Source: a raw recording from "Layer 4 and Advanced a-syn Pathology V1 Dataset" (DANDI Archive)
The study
Alpha-synuclein preformed fibrils, which seed Lewy-like aggregates, were injected into mouse primary visual cortex (V1), and neuronal calcium was imaged there in living mice 3-6 months later in layer 4, and at a more advanced stage in another mouse line.

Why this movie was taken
It is one of many runs collected to follow neuronal activity; nobody chose it for what it shows. It is a spontaneous run in Scnn1a-Cre:GCaMP8s mouse 1085, 5 months after injection; the file does not say whether this mouse got fibrils or was a control. Two-photon imaging of GCaMP8s, mainly in layer 4 excitatory neurons, which brightens when they fire and does not label aggregates. Left: fluorescence, fixed contrast. Right: same field, rise above each pixel's 30th percentile in this clip, 0% (black) to +88% (white); fine speckle is noise and embossed edges are tissue motion. The clip is 59.6 s (150 frames) from a 3000-frame run at 10 Hz; 4 raw frames are averaged per frame, so fast events are blurred. Frames were rigidly aligned and smoothed. Scale is not recorded; the view may be rotated or mirrored.

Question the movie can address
Which cells change in brightness during this minute, when, and how are the changes arranged in space and time?

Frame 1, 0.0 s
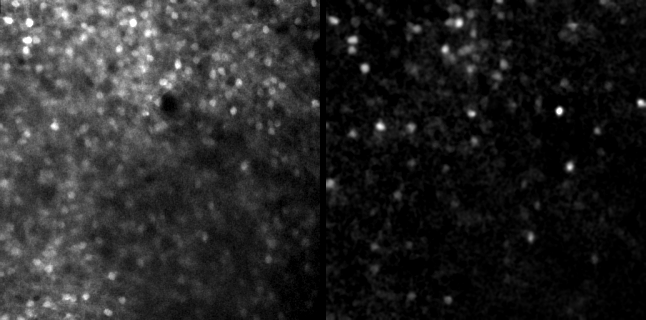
Layer 4 excitatory neurons in this patch of mouse V1 are sparsely active as the clip opens: a couple of dozen scattered somata sit clearly above their own baselines, while most show little or no rise. In the living cortex these cells receive visual input from the thalamus, excite one another and pass activity mainly to layer 2/3. Without a stimulus, recurrent input, ongoing thalamic drive and arousal still make them fire. Each spike opens voltage-gated calcium channels, and GCaMP8s brightens as it binds the calcium, so a bright soma reports recent spiking.

Resting fluorescence shows densely packed small cell bodies in haze that is probably neuropil plus out-of-focus cells. The round dark gap is probably a blood vessel, which lacks indicator. Cells are dimmer across the region beyond it, perhaps from weaker expression, overlying vessels or a tilted imaging plane, so few active cells there need not mean silence.

The strongest rises are in single, well-separated somata, including two in the dim region, while a looser group of weaker ones lies in the bright tissue. One frame cannot show whether that group fires together. The run can test the timing and grouping of activity, but not whether alpha-synuclein altered it, since aggregates are unlabelled and treatment is unknown.

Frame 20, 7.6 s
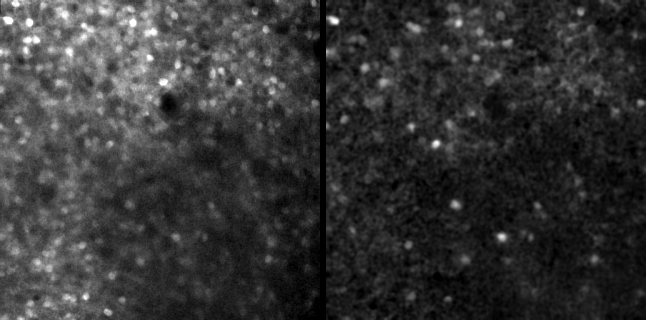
Layer 4 activity turns over from cell to cell: most somata that were strong at the start quiet within seconds while others take over. Of two neighbouring neurons across the bright tissue from the vessel, one fades by about 4 s while the other stays raised past 6 s. A third beside them is moderately raised from about 4.4 to 6 s, dips near 7 s and is strongest now, so it probably fired in two bouts. Another neuron near the vessel jumps by 4.0 s, then sinks gradually. GCaMP8s usually decays in well under a second or so, so glows lasting seconds probably reflect repeated spiking rather than one burst.

The loose group does not act as a unit, since one member fades by 2.4 s while another peaks around 5-6 s. In the dim region one soma fades, brightens again near 4 s, then declines, and two others are now active, so those cells are not silent.

A diffuse rise comes at 0.8 s, at 4.0 s and again now. Cells keep their positions through all three, so sideways tissue motion explains little of it. Shared neuropil input fits, though a small depth change is possible.

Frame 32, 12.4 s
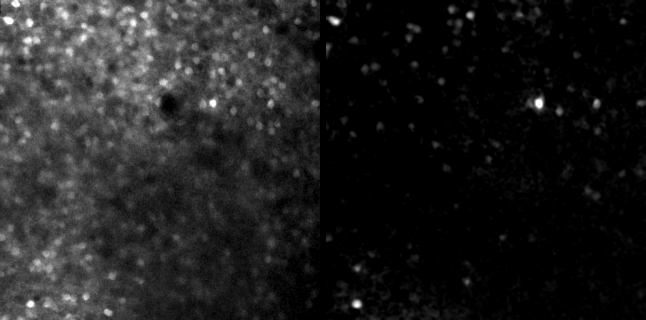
Layer 4 drops into a quiet moment after a brief, widespread rise, while one neuron beside the vessel fires hard through both. That neuron is slightly raised at 10.8 s, reaches the top of the scale by 11.6 s and holds there now, so its rise outlasts the shared one and probably reflects a burst or sustained spiking. The fainter spot touching it could be a co-active neighbour or spilled light.

At 11.6 s the bright tissue and the tissue around the vessel lift by about a fifth, but a cell-rich patch far from the vessel by only about a tenth. That unevenness fits indicator-filled neuropil driven by a volley of shared input better than a uniform change in illumination. By 12.4 s the background has fallen unusually low, and many somata raised since the start drop with it. A shift in imaging depth could also produce this swing, so the quiet is not certainly neuronal.

Turnover continues: the cell strongest at 7.6 s stays active to 11.6 s and is now faint, and the dim region's active somata have nearly all faded. A distant neuron near the field's edge has just lit up, with no sign of activity spreading to it through the cells between.

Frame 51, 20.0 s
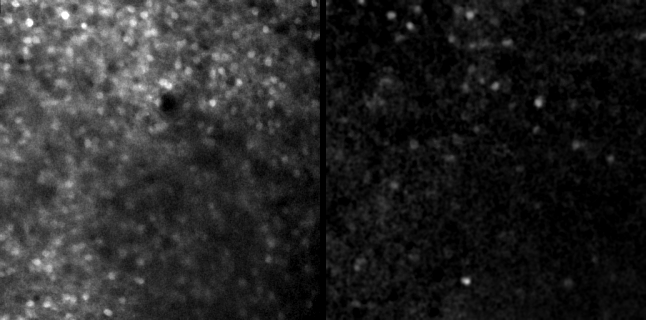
Layer 4 stays quiet overall until about 16 s, yet a few neurons keep firing through the lull, so their activity is not simply following the shared background. The vessel-side neuron remains near the top of the scale to 14.8 s, dips at 15.6 s, partly recovers until 17.2 s and is still modestly raised now. That is far slower than GCaMP8s decay, so its spiking is probably tapering unevenly rather than stopping at once. The spot touching it nearly vanishes by 14.8 s while the neuron itself stays bright, which favours a separate neighbour or process over spilled light.

The distant edge neuron dips near 13.2 s, is strong again by 14.4 s and has faded by 17.6 s, probably from separate bouts of spikes.

The diffuse signal returns by 16.8 s, peaks at 17.2 s, sinks again at 18.4 s and is modest now, perhaps as neuropil input resumes in bursts, though a depth shift could still contribute. New cells take over: two near neighbours in the bright tissue and one isolated soma in the dim region, which remains active now. Their wide separation gives no sign of a travelling wave.

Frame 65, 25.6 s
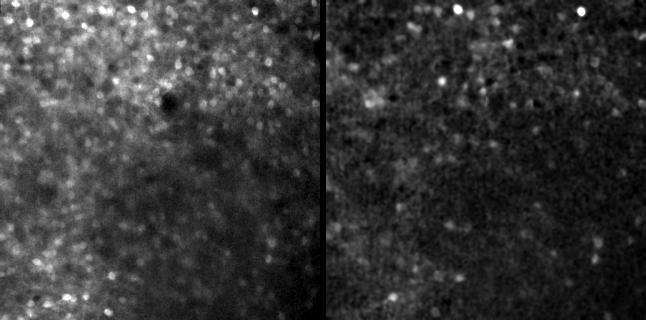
Layer 4 comes out of its lull through separate bouts in individual cells, first around the vessel and then elsewhere. The vessel-side neuron that had been tapering fades by about 21 s. A different neuron, abutting the vessel, has climbed since about 20 s, peaks at 22.0-23.2 s and is largely gone by 25.6 s, consistent with repeated spiking. Two close neighbours rise around 20.8-22.0 s, perhaps through shared input, but one is fading by 22.8 s while the abutting cell stays bright, so they are not locked together.

A neuron at the field's edge switches on between 22.8 and 23.2 s and stays at the top of the scale, consistent with repeated spiking. By 25.6 s a second edge neuron and an isolated soma between it and the vessel have flared. This order does not trace a steady wave, and the dim-region cell active at 20.0 s had already faded.

From 22.8 to 24.4 s a patch with fine strands, in the tissue beyond the vessel from the bright side, glows above its surroundings, probably active dendrites and axons. The wider background rises at 22.8 s, dips, then rises again now. Cells keep their positions, and most dark spots now are somata, bright at rest, that do not share the rise. Neuropil input fits this, though a depth change remains possible.

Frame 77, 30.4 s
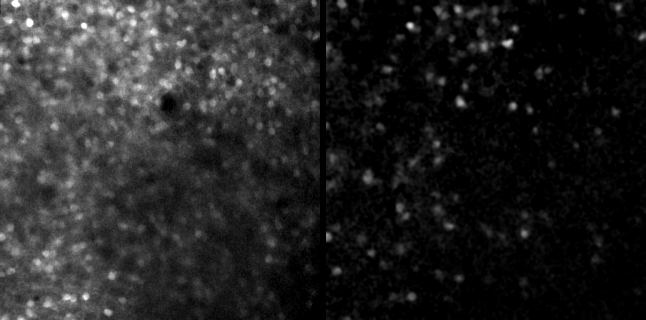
Layer 4 hands activity to a new set of neurons, with overlapping bouts rather than a clean switch. The two edge neurons stay near the top of the scale to about 28 s. One then fades to almost nothing by now, while the other is still at about half its peak. The isolated soma that flared with them dims from about 29 s and is weak now, so their bouts end separately.

A neuron a few cell widths from the vessel starts rising at 26.4 s, peaks near 28.0 s and remains raised. By 28.0 s a cell across the vessel and a more distant soma, already weakly active, have strengthened; both are still active. These overlaps could reflect shared input, but cells between them stay weak and their time courses differ. Two close neighbours beyond the vessel rise together around 29.6 s, and a dim-region soma is active now.

The background swings up at 28.0 and 29.6 s and drops sharply now, while several somata persist. Cells keep their positions through these swings, and the dark cell-sized spots at the high points are mostly somata, bright at rest, that do not share the rise. Neuropil brightening around quiet cell bodies fits this better than sideways movement, though a small depth change is not excluded.

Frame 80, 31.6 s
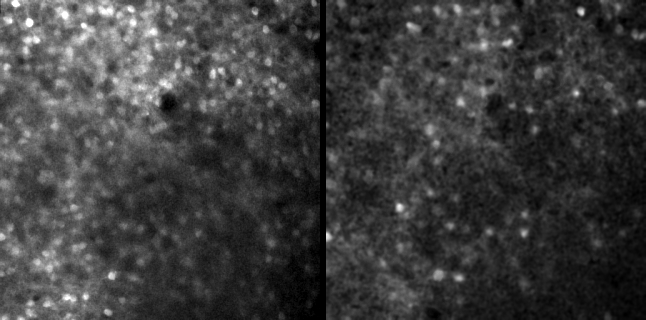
Layer 4 moves from a lull into another widespread rise within about a second, while individual neurons keep their own timing. The diffuse signal stays low at 30.8 s, begins returning at 31.2 s, most clearly beyond the vessel, and now covers the field, lifting bright and dim tissue alike by a fifth to a quarter. The vessel cannot rule out a change in illumination, since it has almost no signal to scale. A volley of shared input to neuropil would fit the rapid, initially uneven rise. Many of the scattered dark cell-sized spots are quiet somata that do not share it, and cells keep their positions, though a depth shift remains possible.

The neuron a few cell widths from the vessel, active since 26.4 s, stays raised through both phases and fades only slowly. One soma in the dim region appears by 30.8 s, holds to 31.2 s and is weaker now, so it declines as the background rises. Two neighbours at the margin of the dim region and an isolated soma near the field's edge stand out above the haze now. Their separation suggests scattered recruitment, not spread from cell to cell.

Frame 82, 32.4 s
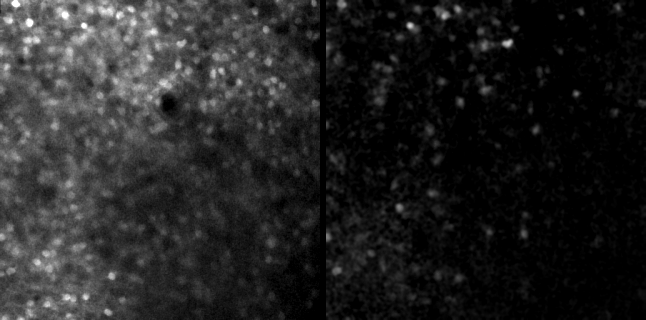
Layer 4's widespread rise collapses within 0.8 s, leaving scattered neurons still active. The diffuse signal is already weaker at 32.0 s and nearly gone now, with a faint remnant in the bright tissue away from the vessel. Neuropil calcium clearing after a brief volley could fall this fast, since GCaMP8s is a quick sensor. The resting pattern of cells and gaps changes no more than it usually does over such an interval, so nothing points specifically to a depth shift, though a small one cannot be excluded.

Somatic activity does not simply follow this drop. In the bright tissue, one soma keeps most of its brightness while its near neighbour dims steadily, and a third, farther out, is stronger now than at 32.0 s. These differences favour cell-specific spiking over a uniform optical change. The isolated soma near the field's edge is still at full strength at 32.0 s, as the background falls, and halves only now, consistent with a brief burst. The two neighbours at the dim region's margin fade along with the background, so their apparent recruitment at 31.6 s may have been partly inflated by the shared rise.

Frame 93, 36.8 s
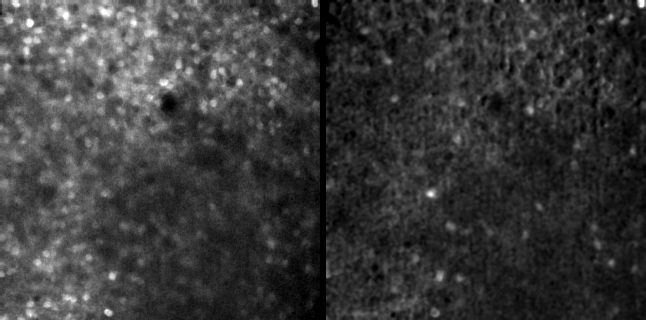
A layer 4 neuron in the lower-density tissue far from the vessel fires a strong bout. It rises by 33.2 s, reaches the top of the scale by 33.6 s, holds through 34.8 s, then declines and is only modestly raised now, as expected if a burst of spikes was followed by weaker firing. A close neighbour brightens by 33.6 s and fades sooner. The two may share input, but their unequal courses argue against tight coupling.

Near the vessel, two neighbours on one side and a soma across it are raised around 34.0-34.4 s, while the bright-tissue soma from 32.4 s slowly fades.

The background returns by 33.6 s, falls almost to nothing at 35.2-36.0 s, and is back now with embossed edges, so tissue movement probably contributes to this swing. Against that, one isolated soma at the margin of the dim region, undetectable at 36.0 s, now stands well above its surroundings, which favours a fresh burst in that cell.

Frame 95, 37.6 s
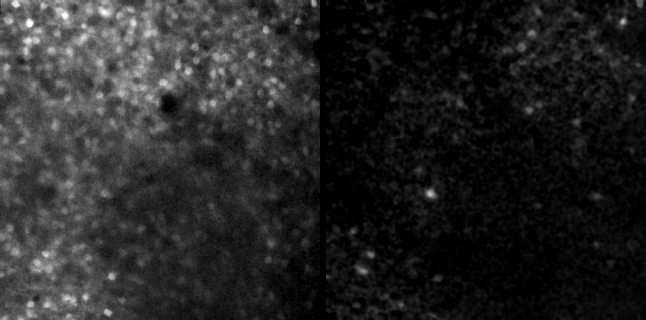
The soma at the margin of the dim region confirms its burst: it grows stronger at 37.2 s as the shared background falls, and has dropped by about a third now. A passing depth shift would be unlikely to brighten one cell while its surroundings dim, so this is probably a short run of spikes, with calcium now beginning to clear or firing beginning to slow.

Other layer 4 neurons follow their own timing. Two close neighbours across the vessel stand out together at 37.2 s, then both weaken, one more than the other. Two weaker somata in the bright tissue last through 37.2 s and are nearly lost now. In the separate cell-rich patch far from the vessel, two nearby neurons flare only now, perhaps through shared local input.

The diffuse signal falls in two steps, and the embossed edges are mostly gone by 37.2 s. Settling tissue could explain much of the first drop, while waning neuropil activity or a remaining depth change could explain the second.

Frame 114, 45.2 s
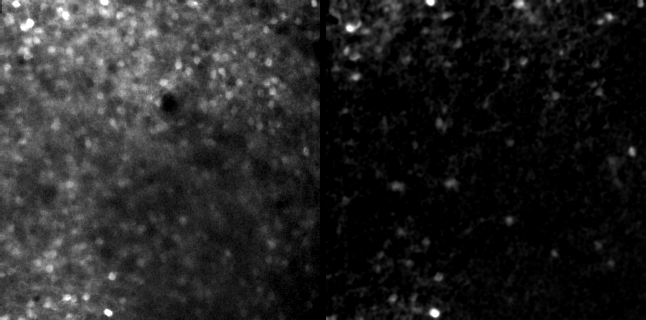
Layer 4 sinks into its quietest stretch so far, then restarts through a few separate neurons before the shared background returns. At 38.0 s the bright tissue alone lifts by about a sixth while the dim region is already falling, too uneven for a change in illumination; local neuropil input fits, although the tissue shifts then too. The margin soma weakens by 38.4 s, and the flare of two neurons in the cell-rich patch is over, so it was brief. Around 40.0 s a loose cluster at the far end of the bright tissue is active, and a soma at the field's corner reaches the top of the scale. By 41.6 s that corner soma is weak and almost no other cell stands above baseline. The cell bodies stay sharply visible at rest, so the plane is not lost. Reduced shared input is likely, though a small depth change could deepen the lull.

By 42.4 s an edge neuron beside the dim region fires strongly, with scattered weaker cells, while the background is still low. That favours real spiking; it lasts to 44.0 s and is weaker now. A neuron bordering the cell-rich patch climbs from 42.4 s to the top of the scale by 44.8 s, probably as repeated spikes accumulate calcium.

Several somata at the far end of the bright tissue now flare together, perhaps through shared local input, but blurred cells and embossed edges there make movement a rival.

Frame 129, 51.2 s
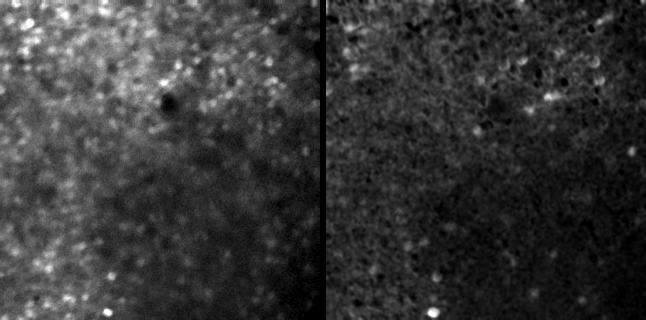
Layer 4 falls into another deep lull and then restarts, while two neurons stay bright through the lull, one bordering the cell-rich patch and one at the edge of the bright tissue. The first dips at 47.2-47.6 s, when almost every other soma is at baseline, then recovers to the top of the scale. The second fades only from about 49 s. Both glows are too long for one burst, so these cells probably keep spiking. The edge neuron beside the dim region also persists, weakly. In the bright tissue, one isolated soma rises briefly and weakly around 48.0 s while the background is still low, which favours a real burst. Two adjacent neurons flare together at 50.4 s, perhaps through shared input.

The diffuse signal returns by 49.2 s, and three somata that were raised at 45.2 s reappear with it. They could be driven together, or a repeated depth shift could bring them back into focus. They no longer stand out now, despite a stronger background. Cells now look blurred, with bright crescents beside dark spots around the vessel, so movement probably contributes to this last rise and sharpens the apparent flares there.

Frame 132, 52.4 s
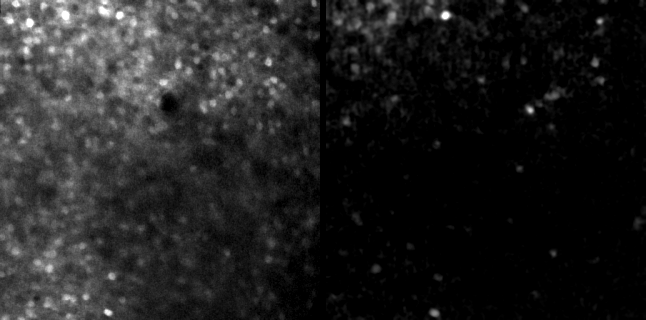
Layer 4's widespread rise collapses within about a second, but single neurons start, hold or end their bouts independently. By 52.0 s the tissue has settled back, yet the haze still covers the bright tissue while it has already left the dim region, so lateral movement alone does not explain it. Only a weak remnant is left in the bright tissue now; waning neuropil input fits, though a residual depth change could contribute.

A neuron at the far margin of the bright tissue jumps to the top of the scale at 52.0 s as the haze falls and is still strong now, probably from a fresh burst. Near the vessel, several close neighbours strengthen at 51.6 s; one stays bright now while the others fade. These flares outlast the embossed edges, so movement alone does not explain them.

The persistent neuron bordering the cell-rich patch finally declines, so its spiking is probably slowing, and the edge neuron beside the dim region has faded.

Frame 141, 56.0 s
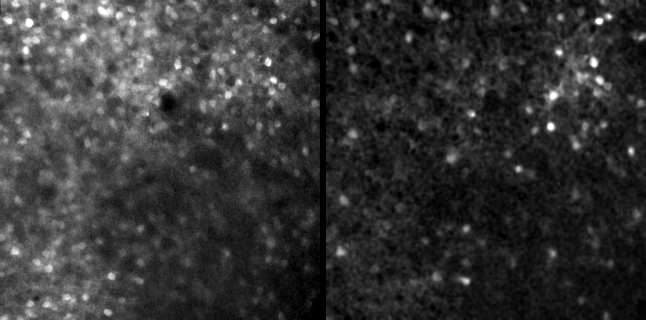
Layer 4 restarts from near-silence at 52.8 s with the clearest locally grouped activity so far, in the tissue on one side of the vessel. Two neighbouring neurons there are strong by 53.6 s. By 54.4 s a third cell nearer the vessel and a compact soma beside it join them at full strength, and both stay bright to the present. Both were already partly raised at 53.6 s. Such overlap suggests shared input or mutual excitation, though the staggered onsets do not show that one cell drives another.

Fine strands and a patch of haze surround the third cell, probably active dendrites and axons. A strand-filled patch glowed in this same tissue at 22.8-24.4 s. At 54.4 s the bright tissue across the vessel and the cell-rich patch hardly change, so a whole-field depth shift explains the glow poorly.

The activity is not purely local: a dim-region soma peaks at 54.4-54.8 s and has faded now, and the edge neuron beside the dim region fires again, peaking near 55.2 s. The shared background returns unevenly, in the dim region and around the group by 54.4 s, in the bright tissue by 55.6 s and in the cell-rich patch only now. The far-margin neuron from 52.0 s has weakened, consistent with a short burst.

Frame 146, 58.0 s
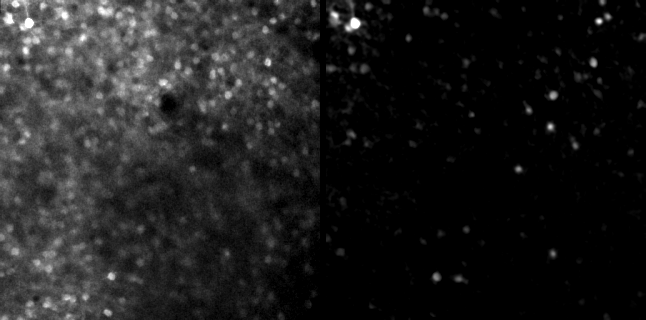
Layer 4 ends the shared rise and drops toward silence, while a new local burst starts at the far corner of the bright tissue, across the vessel from the earlier group. One neuron there, bright at rest but not above baseline at 56.0 s, flares by 57.6 s and reaches the top of the scale now. Adjacent somata and a fine strand, probably a dendrite or axon, light up with it. They brighten as the rest of the field darkens, so strong local spiking, perhaps through shared input or mutual excitation, explains this better than a depth shift.

The earlier group winds down unevenly. Its strands and haze are mostly gone by 57.6 s, while the compact soma and third cell stay strong until then and are weaker now, probably as spiking slows. The third cell's dip at 56.8 s, amid blurred surroundings, may be movement.

The diffuse rise peaks at 57.2 s with embossed edges and is gone by now; tissue movement probably adds to any fall in neuropil activity.

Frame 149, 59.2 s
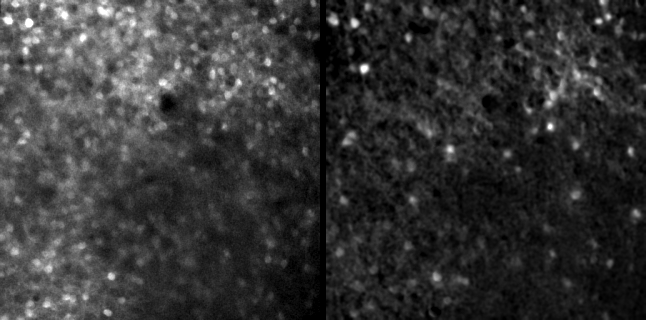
Layer 4 reaches near-silence at 58.4 s, then restarts across much of the field within about 0.8 s. The group beside the vessel fires again: the compact soma dips, then climbs to near the top of the scale, and branching strands glow again around the third cell, probably its dendrites or nearby neuropil. The earlier winding down was therefore a pause, not an end. The same local pattern returning favours shared input or mutual excitation, but bright crescents beside dark spots there, after a slow sideways drift, mean that movement may sharpen it.

The corner neuron holds through the lull and is now fading, its fine strand lost by 58.4 s, consistent with a short burst. A bright-tissue soma not far from it jumps only now. Several isolated somata in or near the dim region rise from 58.8 s, while another there, active at 58.0 s, fades, so recruitment is scattered and cell-specific.

The diffuse rise starts at 58.8 s. As a fraction of resting signal it is now nearly twice as strong around the group and in the dim region as in the bright tissue across the vessel. That unevenness suits neuropil input better than a change in illumination, though depth movement remains possible.

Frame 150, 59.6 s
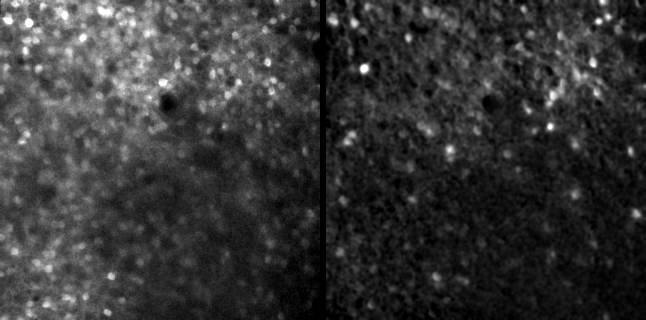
Layer 4 ends the clip in the middle of another shared rise, which is beginning to wane in the dim region but still grows in the bright tissue. Several isolated somata in and around the dim region fade within 0.4 s, as expected if brief spiking has stopped. One at the field's edge and another at the near margin of the dim region hold. The bright-tissue soma that jumped at 59.2 s stays at the top of the scale, which supports a real burst. Beside the vessel, the compact soma is still strong and a few neighbours brighten, so that group remains active. Dark spots beside bright cells there probably reflect the slow sideways drift, which may sharpen the pattern.

Over the minute, activity is mostly scattered bouts in single neurons, from under a second to about ten seconds long, with occasional local groups and no visible travelling wave. The repeated diffuse swings do not track sideways movement and are uneven across the tissue, so they probably include shared neuropil input, but this clip cannot exclude depth movement.

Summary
Layer 4 excitatory neurons in V1 receive thalamic input and excite one another, so they fire even without a stimulus. GCaMP8s brightens as spikes admit calcium. Over this minute, scattered neurons took turns in bouts lasting from under a second to about ten seconds. Glows that far outlast the sensor's decay, such as the vessel-side neuron from about 11 s to 20 s and the neuron bordering the cell-rich patch from about 42 to 52 s, probably reflect repeated spiking.

A diffuse signal rose and fell over these bouts, with rises near 11.6, 17.2, 28.0, 29.6, 31.6, 36.8, 51, 57.2 and 59.2 s, and lulls near 12.4-16, 35-36, 40.5-42, 47.2, 52.8 and 58.4 s. Few somata stayed active in the lulls, but some kept firing through them. Local grouping was clearest beside the vessel from 53.6 s, where haze and strands, probably active dendrites or axons, glowed around several somata. That group weakened by 58.0 s and was active again by 59.2 s.

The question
The movie answers partly. It shows clearly that single, well-separated somata change at different times: the strong cells at 0.0, 25.6, 36.8 and 52.4 s are almost entirely different sets. Neighbours sometimes overlap, most convincingly at 53.6-56.0 s and at 57.6-58.0 s, but often start or stop separately. No travelling wave is visible, though averaging to 0.4 s would hide a fast one. Movement intrudes at 36.8, around 44-45 and at 51 s, and a slow drift grows from 56 s. Over the whole minute, however, the diffuse swings do not follow sideways displacement. A depth change remains possible. Cells bright against a dark field at 52.4 s are safer evidence of spiking. The clip says nothing about alpha-synuclein effects, since treatment is unknown and aggregates are unlabelled.

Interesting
1. Some neurons are active repeatedly. A bright-tissue soma that is strong at 0.0 s appears at the same place at the top of the scale at 59.6 s, one near the vessel is raised at 36.8 and again at 52.4 s, and an edge neuron beside the dim region fires at 42.4 and again at 55.2 s. They may be unusually excitable or strongly driven. I am fairly sure these are the same cells, but unsure why they recur. The full 3000 frames and repeat sessions could test whether activity is concentrated in a stable minority.

2. The tissue beside the vessel lights up repeatedly with its strands: at 22.8-24.4, 54.4-57.2 and 58.8-59.6 s. This could be a shared-input or mutually connected subnetwork. Confidence is moderate for the first two and lower for the last, when drift intrudes. Motion-corrected correlations, shared visual tuning and single-cell photostimulation would test it.

3. Diffuse swings recur every several seconds and are, as a fraction of resting signal, about as large in the dim region as in the bright tissue. They are often uneven across the field, and quiet cell bodies gain less than half the contrast that uniform brightening would give, so a change in illumination alone explains them poorly. In layer 2/3 of mouse V1, stimulus-independent neuropil fluctuations are coherent over at least 200 micrometres (PMC5519560), and GCaMP8 sensors give strong neuropil signals (PMC10060165). The swings could follow arousal or locomotion, through neuropil input, depth movement or both. Confidence in some neuropil input is moderate. Two other spontaneous runs of the dataset, one from this mouse, show similar swings about two-thirds as large. Pupil and running records, with a calcium-insensitive second fluorophore, would separate these causes.

